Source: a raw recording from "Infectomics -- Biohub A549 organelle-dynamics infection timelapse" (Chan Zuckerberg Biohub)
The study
Live A549 human lung adenocarcinoma cells carrying a fluorescent organelle reporter and a viral-infection sensor are imaged over time by label-free and light-sheet fluorescence microscopy, uninfected or infected with Zika or dengue virus. With this marker the record lists 12 uninfected and 12 dengue fields.

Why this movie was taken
It is one of many fields in a survey of organelle dynamics during infection, not chosen for what it shows. Dengue virus, MOI 5, well C4. Top: green, SEC61B (endoplasmic reticulum); magenta, mCherry viral sensor. From general knowledge, not the record, such sensors are anchored in the ER and move into the nucleus once cut by the viral protease. Bottom: phase of the same field, one plane. 50 frames, 26.6 min apart, 3.5 to 25.24 h after infection (taking the archive's 'hours post perturbation' as the first frame); virus addition is not filmed. Frame 40 is empty (black). 0.182 µm per pixel. Fluorescence is a projection that may miss part of the cells' depth, shown at fixed contrast with gamma 0.7; bright parts can saturate. Bleaching, drift and focus are uncorrected. Fields of one well may overlap.

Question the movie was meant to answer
Do the ER marker, the sensor's distribution, and cell shape and number change over these hours, and if so when and in which cells?

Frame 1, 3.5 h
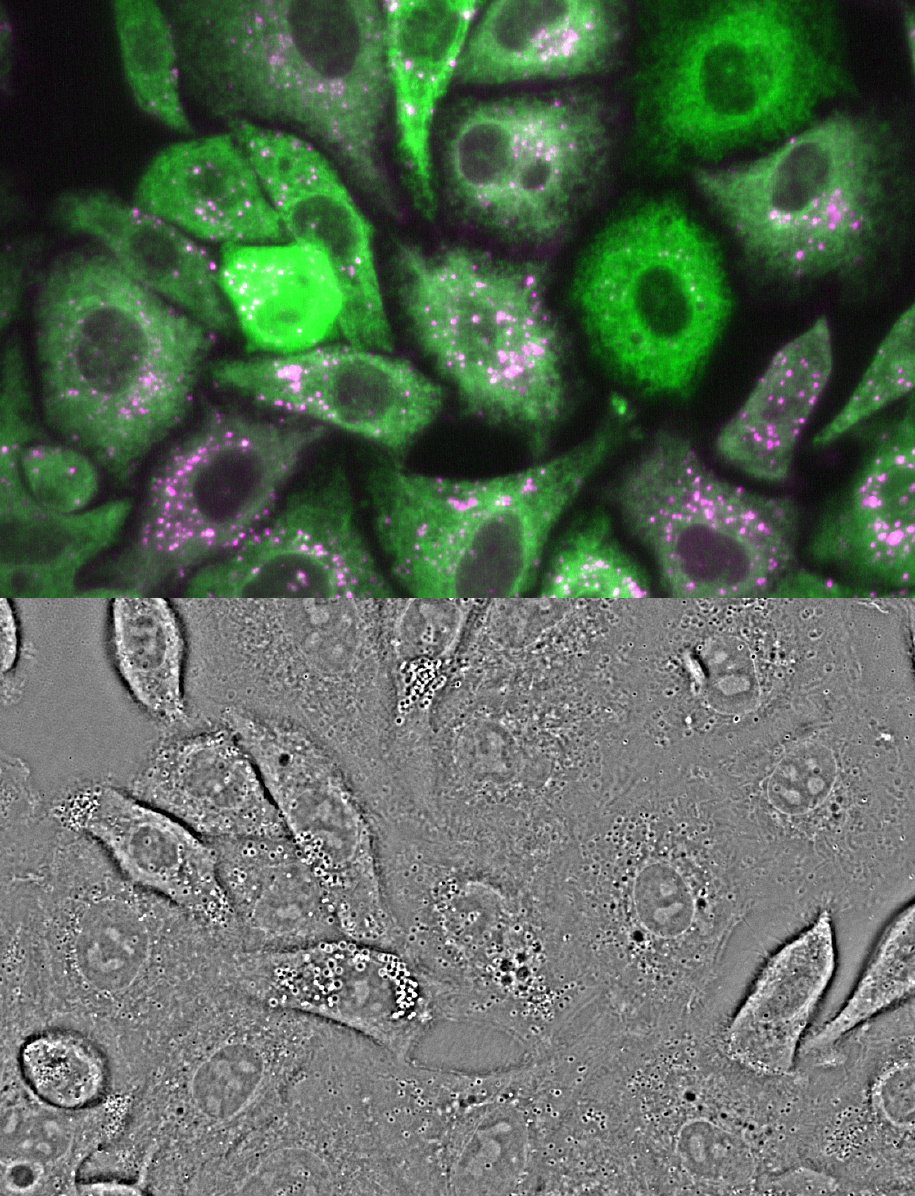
These A549 lung epithelial cells are being watched early in dengue infection, before the sensor reports viral protease in any nucleus. SEC61B belongs to the translocon that threads new proteins into the ER. It marks the organelle dengue depends on: in other work, the viral polyprotein is made and inserted at ER membranes, cut partly by the viral NS2B-NS3 protease, and the membranes are then remodelled into replication sites. The sensor should stay outside the nucleus until that protease frees its mCherry, so the movie asks when, and in which cells, this happens and whether the ER and cell shape change with it.

At present SEC61B fills the cytoplasm and outlines the nuclei, thinning toward the spread edges as ER normally does. Its level differs greatly between neighbours, probably reflecting reporter expression. The nuclei are dark or only faint for mCherry, at the level of uninfected nuclei. The sensor instead lies diffusely over the cytoplasm and in bright puncta, often clustered beside the nucleus. These are probably sensor aggregates or lysosomes, where mCherry resists acid quenching [PMC3931630]. Uninfected cells hold the same puncta, so they are not evidence of cleavage.

Most cells are flat and attached, with clear nucleoli; several contain many refractile granules, perhaps lipid droplets or lamellar bodies. A few are spindle-shaped, and one is compact and rounded. With MOI 5 most cells probably met virus, but nothing here distinguishes infected cells.

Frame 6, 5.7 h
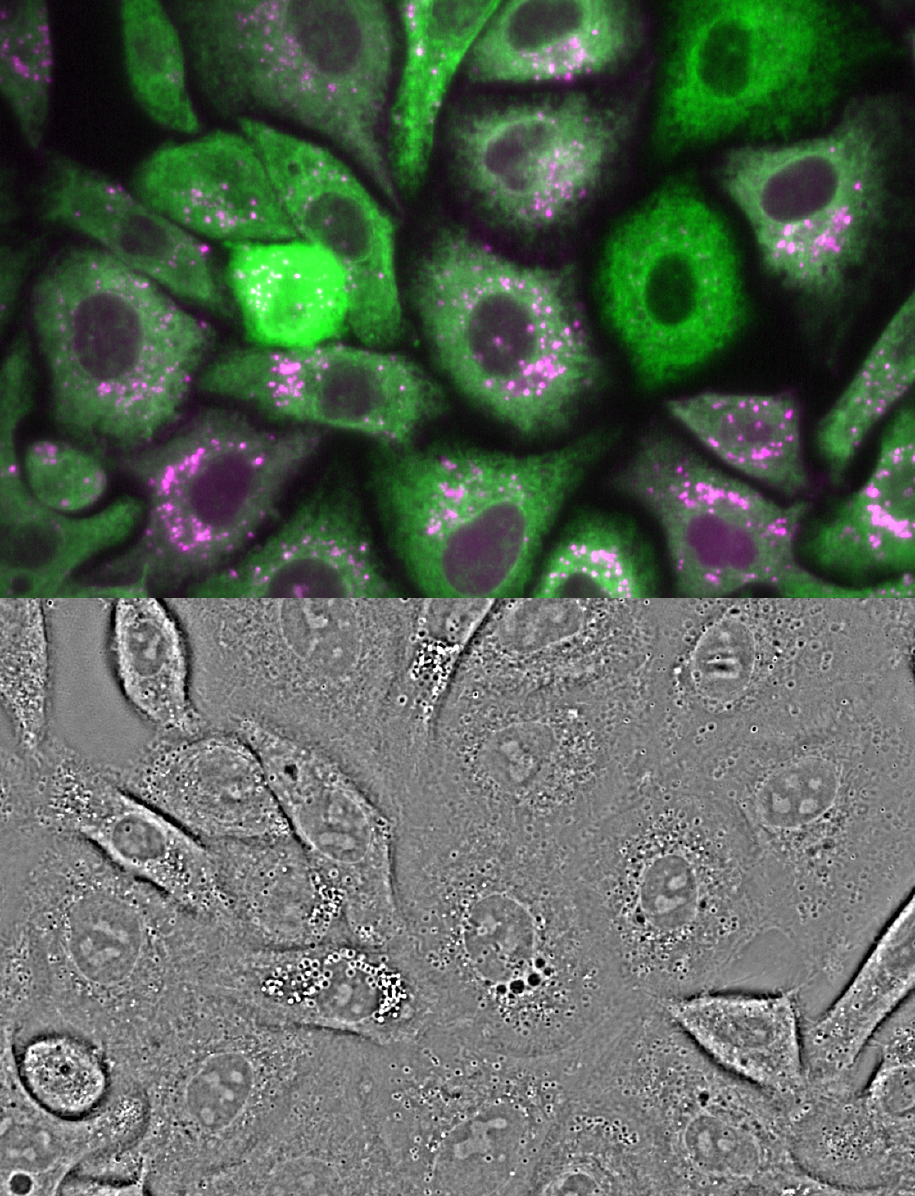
The mCherry sensor is beginning to show a faint, diffuse signal in the nuclei of three flat cells along the lower part of the field, where it is about 1.3 to 1.7 times its level at 3.5 h. Nuclei of the central cell and the other large neighbours have not risen clearly. The three gain a little with each interval, and nuclei of uninfected cells stay flat over the same hours, so this is probably the first release of mCherry by viral protease. The step is still small enough that a shift in imaged depth could contribute. Nuclei of the cells richest in SEC61B stay dark.

The SEC61B network shows no clear collapse or clustering. The sensor puncta gather more tightly beside some nuclei, as lysosomes moving toward the cell centre would.

The cells remain healthy and motile: one elongated cell shortens into a broad wedge, and spreading neighbours close a small gap in the sheet. None visibly divides or dies.

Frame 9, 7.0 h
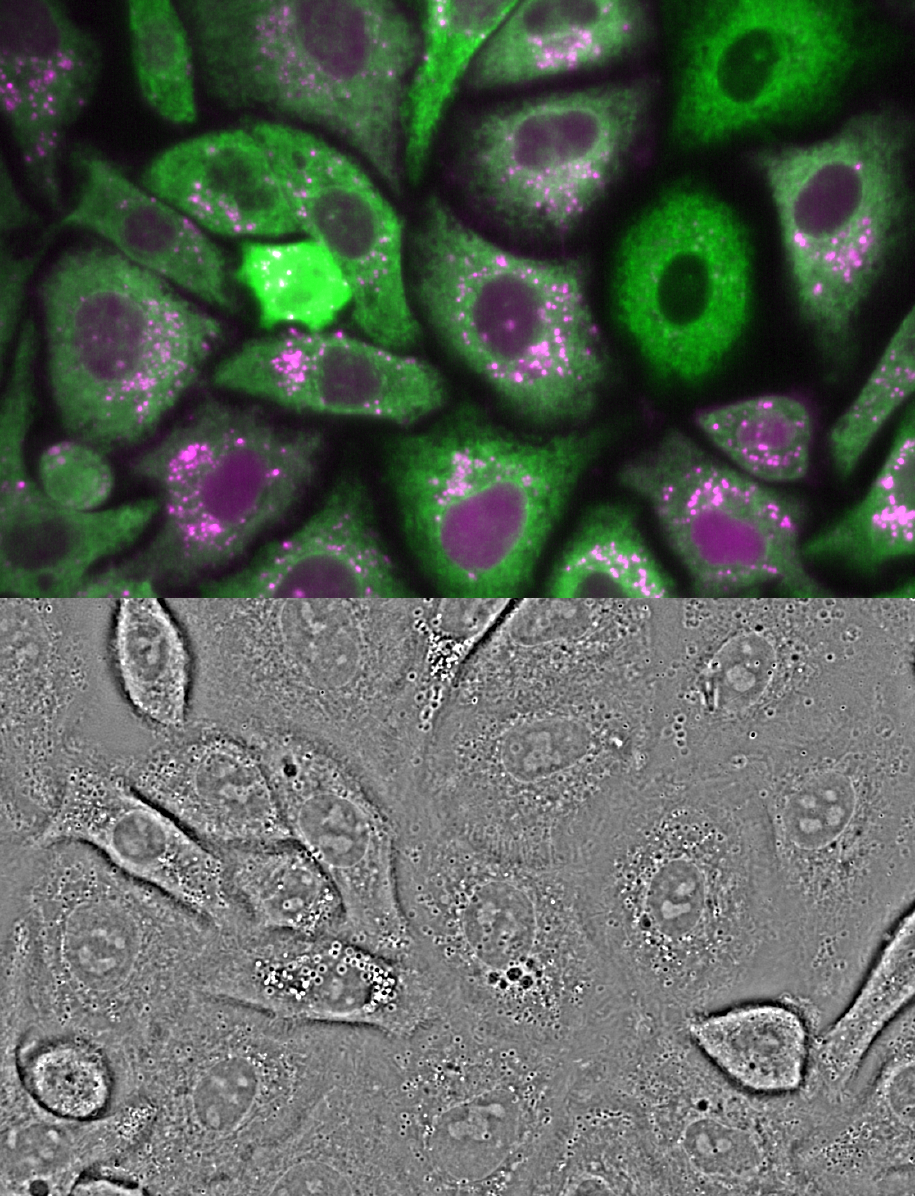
The sensor's mCherry is now building up in the nuclei of particular cells, the pattern expected if dengue protease has begun to cut it. In three flat cells along the lower part of the field, the nuclear signal climbs step by step to about 2.5 times its 3.5 h level by 7.0 h, and the small wedge-shaped cell's nucleus brightens from about 6.6 h. This steady rise, much stronger in some cells than in their neighbours, argues against a focus shift. Slow build-up of free mCherry is also unlikely, because nuclei of uninfected cells carrying the same sensor do not brighten. In another live reporter of dengue protease, nuclear signal began to appear at about 8 h [PMC9640912], a similar time. The puncta persist, so most of that pool is apparently not being released.

The SEC61B-rich cells keep dark nuclei, but they also show little mCherry anywhere; they may express too little sensor to report infection.

The SEC61B network still fills the cytoplasm without obvious collapse. The wedge-shaped cell draws in its corners, and the brightest SEC61B cell shrinks to an angular outline between its neighbours. Both changes could be ordinary motility and need not be infection damage.

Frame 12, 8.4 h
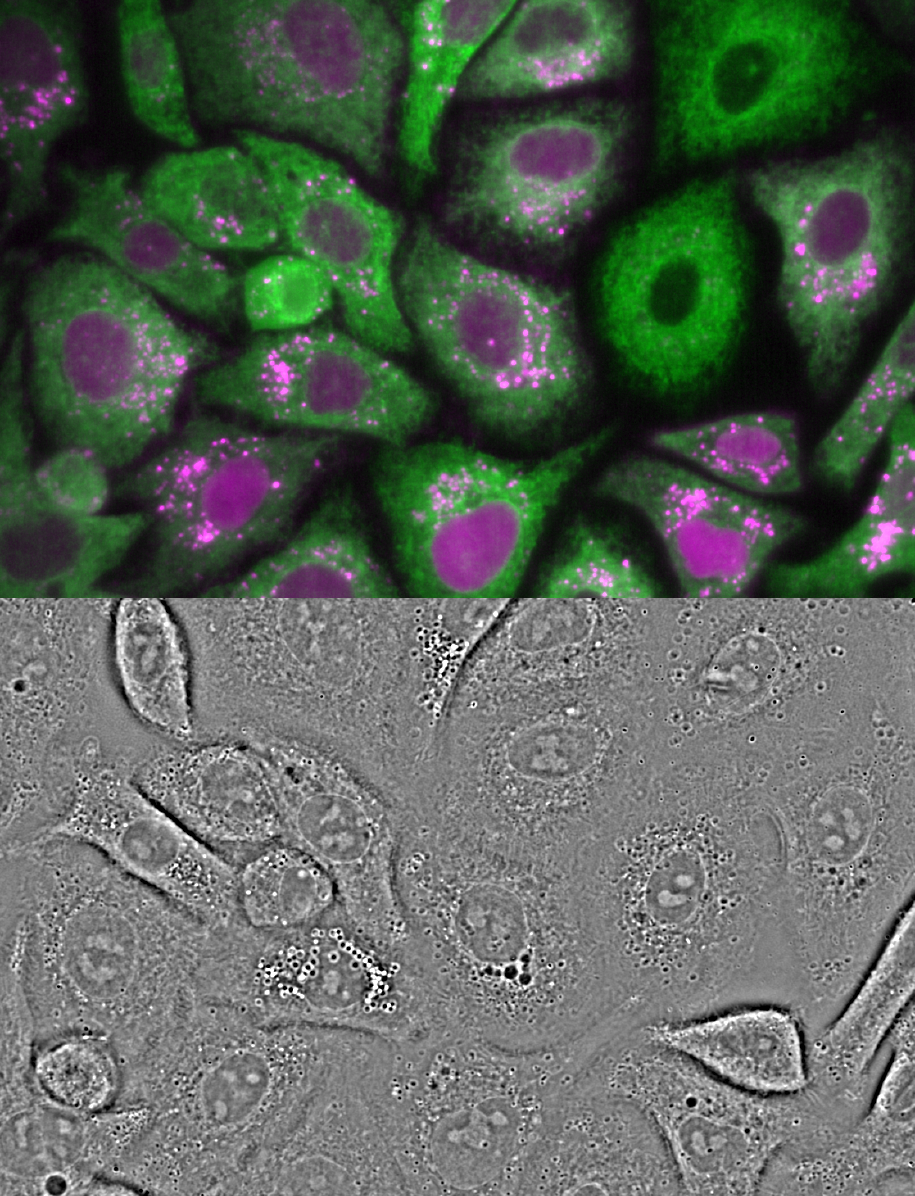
Dengue protease activity, if that is what the sensor reports, now seems to be spreading to more cells and deepening in the early ones. Nuclear mCherry keeps climbing in the three lower flat cells, to about four times its 3.5 h level, and in the wedge-shaped cell. It is also becoming clear in the large flat cell to their left, the cell above the central one and the large cell at the top edge. Meanwhile diffuse mCherry in the cytoplasm starts to fall, which general build-up of free mCherry would not do. Uninfected cells show neither change, so release of the existing sensor is the better reading. Neighbours differing in timing would fit infections starting or advancing at different rates. The two SEC61B-rich cells still have dark nuclei.

The small cell brightest for SEC61B rounds up by 7.5 h, then loses much of its signal while its nucleus stays outlined. It shows no chromosome plate or blebbing, so it may be detaching or dying; rounding out of the imaged depth could explain some of the dimming.

The wedge-shaped cell extends a pointed process again, supporting ordinary motility over damage. SEC61B elsewhere stays spread through the cytoplasm.

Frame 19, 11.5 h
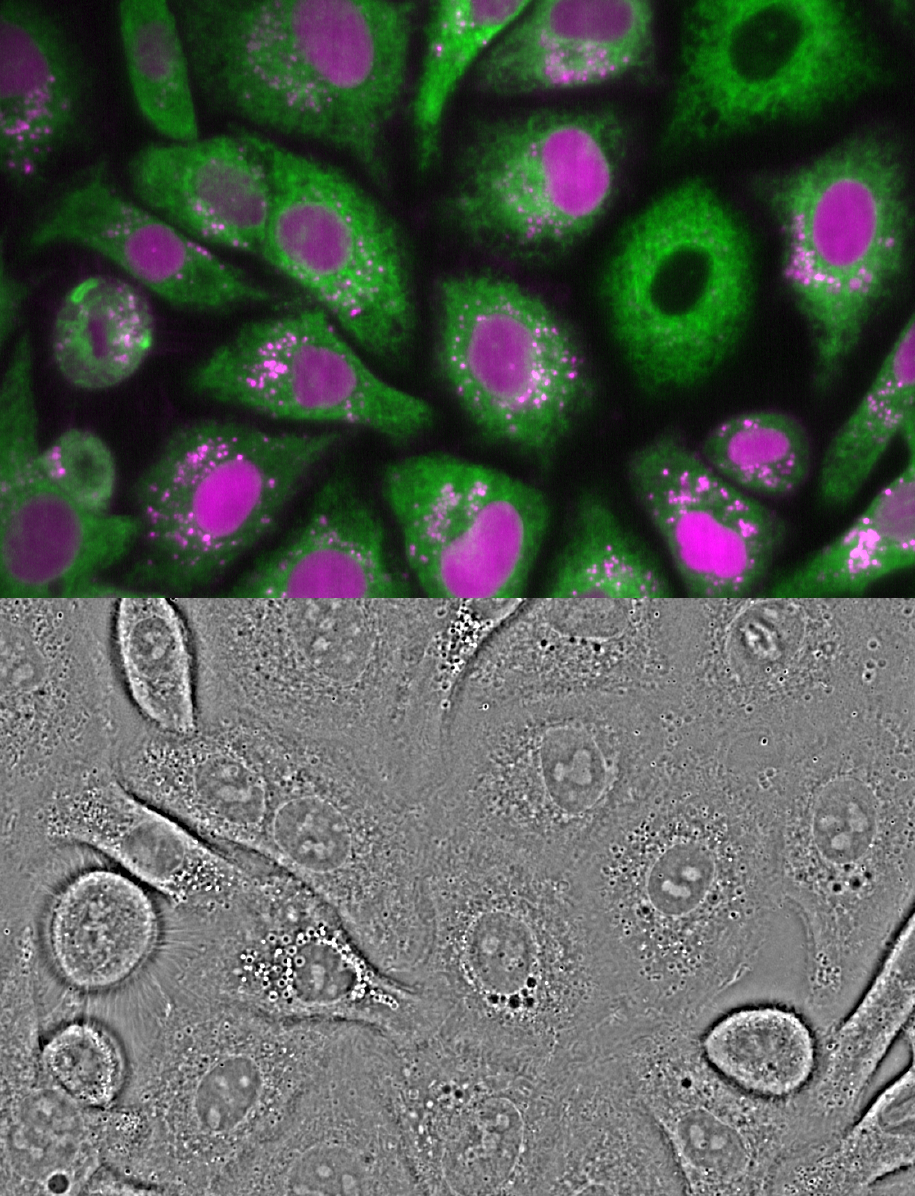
Viral protease cutting, as the sensor would report it, is now widespread. Nuclear mCherry climbs fastest in the cell above the central one and the large cell on the right, and appears late in the lower-left corner cell. Across the sheet, diffuse cytoplasmic mCherry has dropped to less than half its 3.5 h level while total mCherry barely changes. That is redistribution of an existing sensor pool rather than build-up of free mCherry, and uninfected cells show no such shift. The SEC61B-rich cells stay dark.

The cell above centre gathers SEC61B to one side of its nucleus, while the lower middle cell's nucleus becomes kidney-shaped around a patch of ER and puncta. Viral replication membranes could press there, but uninfected cells also carry kidney-shaped nuclei around such a patch, so a centrosome-Golgi region or migration is enough to explain it.

The small rounded cell shrinks by about 9.3 h to a dense remnant wedged between neighbours, which close over the gap; it probably died or was squeezed out. The wedge-shaped cell rounds while keeping mCherry in its nucleus, arguing against mitosis. The large flat cell on the left rounds abruptly after 11.0 h and enters mitosis: it hangs on retraction fibres, and its SEC61B is excluded from a central bar, faintly holding mCherry, that is probably the chromosome plate.

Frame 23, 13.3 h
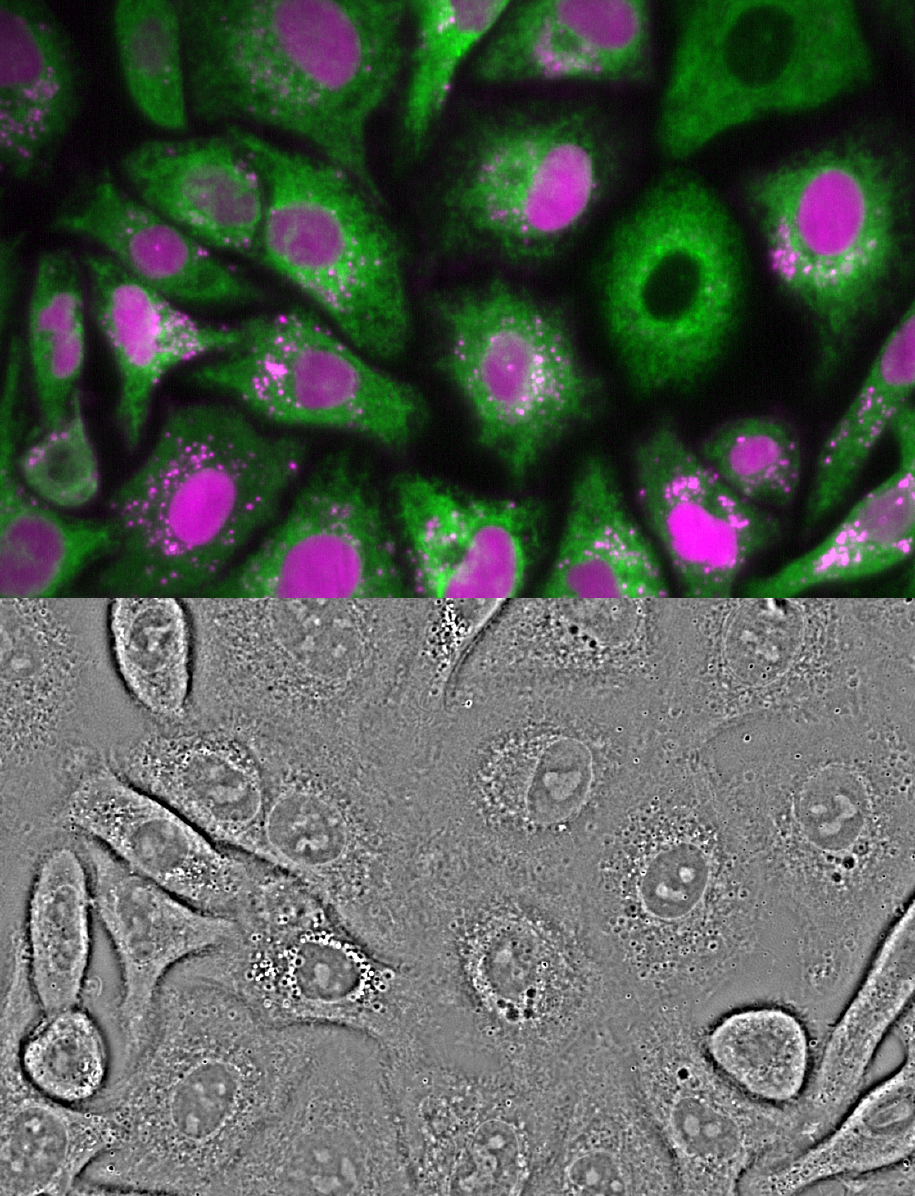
The large cell on the left has completed mitosis, even though its nucleus already held mCherry, so whatever the sensor is reporting has not stopped the cell cycle. By 11.9 h two daughters lie where the rounded cell was, and they then flatten. By 12.4 h both daughters have compact, mCherry-filled nuclei, as expected if freed mCherry is imported once the envelope re-forms, rather than newly cut. Daughters dividing in uninfected fields re-form dark nuclei, so mitosis alone does not load the nucleus with sensor. One daughter carries most of the puncta and the brighter nucleus; the other has a lobed nucleus.

Elsewhere, nuclear mCherry is approaching a plateau in the early cells, while the large cell on the right is still climbing. Diffuse cytoplasmic mCherry has fallen to about a third of its 3.5 h level, so little uncut sensor may remain outside the puncta. The SEC61B-rich cells stay dark.

SEC61B looks concentrated beside the nucleus in the large cell on the right and in the central cell, where an ER and puncta patch crowds one side of the nucleus. The SEC61B-rich cell, which reports no protease, shows a bright perinuclear ring too. Cell thickening or a shift in imaged depth is therefore at least as likely as replication-site remodelling.

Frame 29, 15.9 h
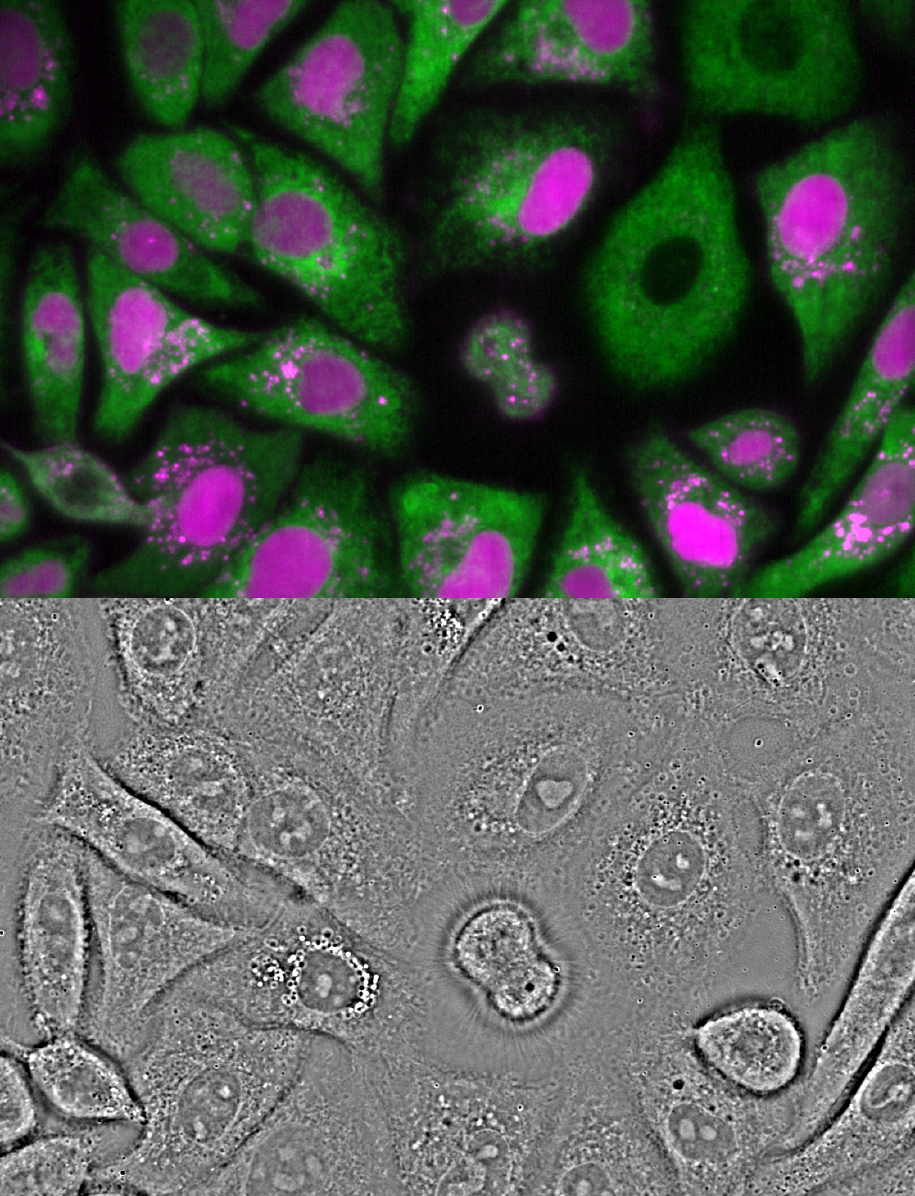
The dengue-exposed sheet is still proliferating: three cells with mCherry-filled nuclei enter mitosis within about 1 h. In the large cell near the top edge, nuclear mCherry floods the whole cell by 14.6 h, two rounded daughters appear by 15.0 h, and both are flattening with refilled nuclei by 15.5 h. The lower-left corner cell empties its nucleus at 15.0 h, is two small rounded cells by 15.5 h, and its daughter nuclei have refilled by 15.9 h. The central cell follows, dispersing its mCherry at 15.5 h and now pinching in two. Release at envelope breakdown and rapid return in daughters fit a soluble, nuclear-imported mCherry pool. In uninfected divisions the sensor stays out of the daughter nuclei, so the pool here has been freed from its anchor, as viral cutting would do.

Perinuclear SEC61B evens out in several cells together at about 14.6 h, including the SEC61B-rich one, suggesting a shift in imaged depth rather than ER remodelling. The cell above centre keeps its one-sided ER, so local remodelling remains possible there. The small rounded lower-left cell re-spreads with a mCherry-poor nucleus, arguing against death.

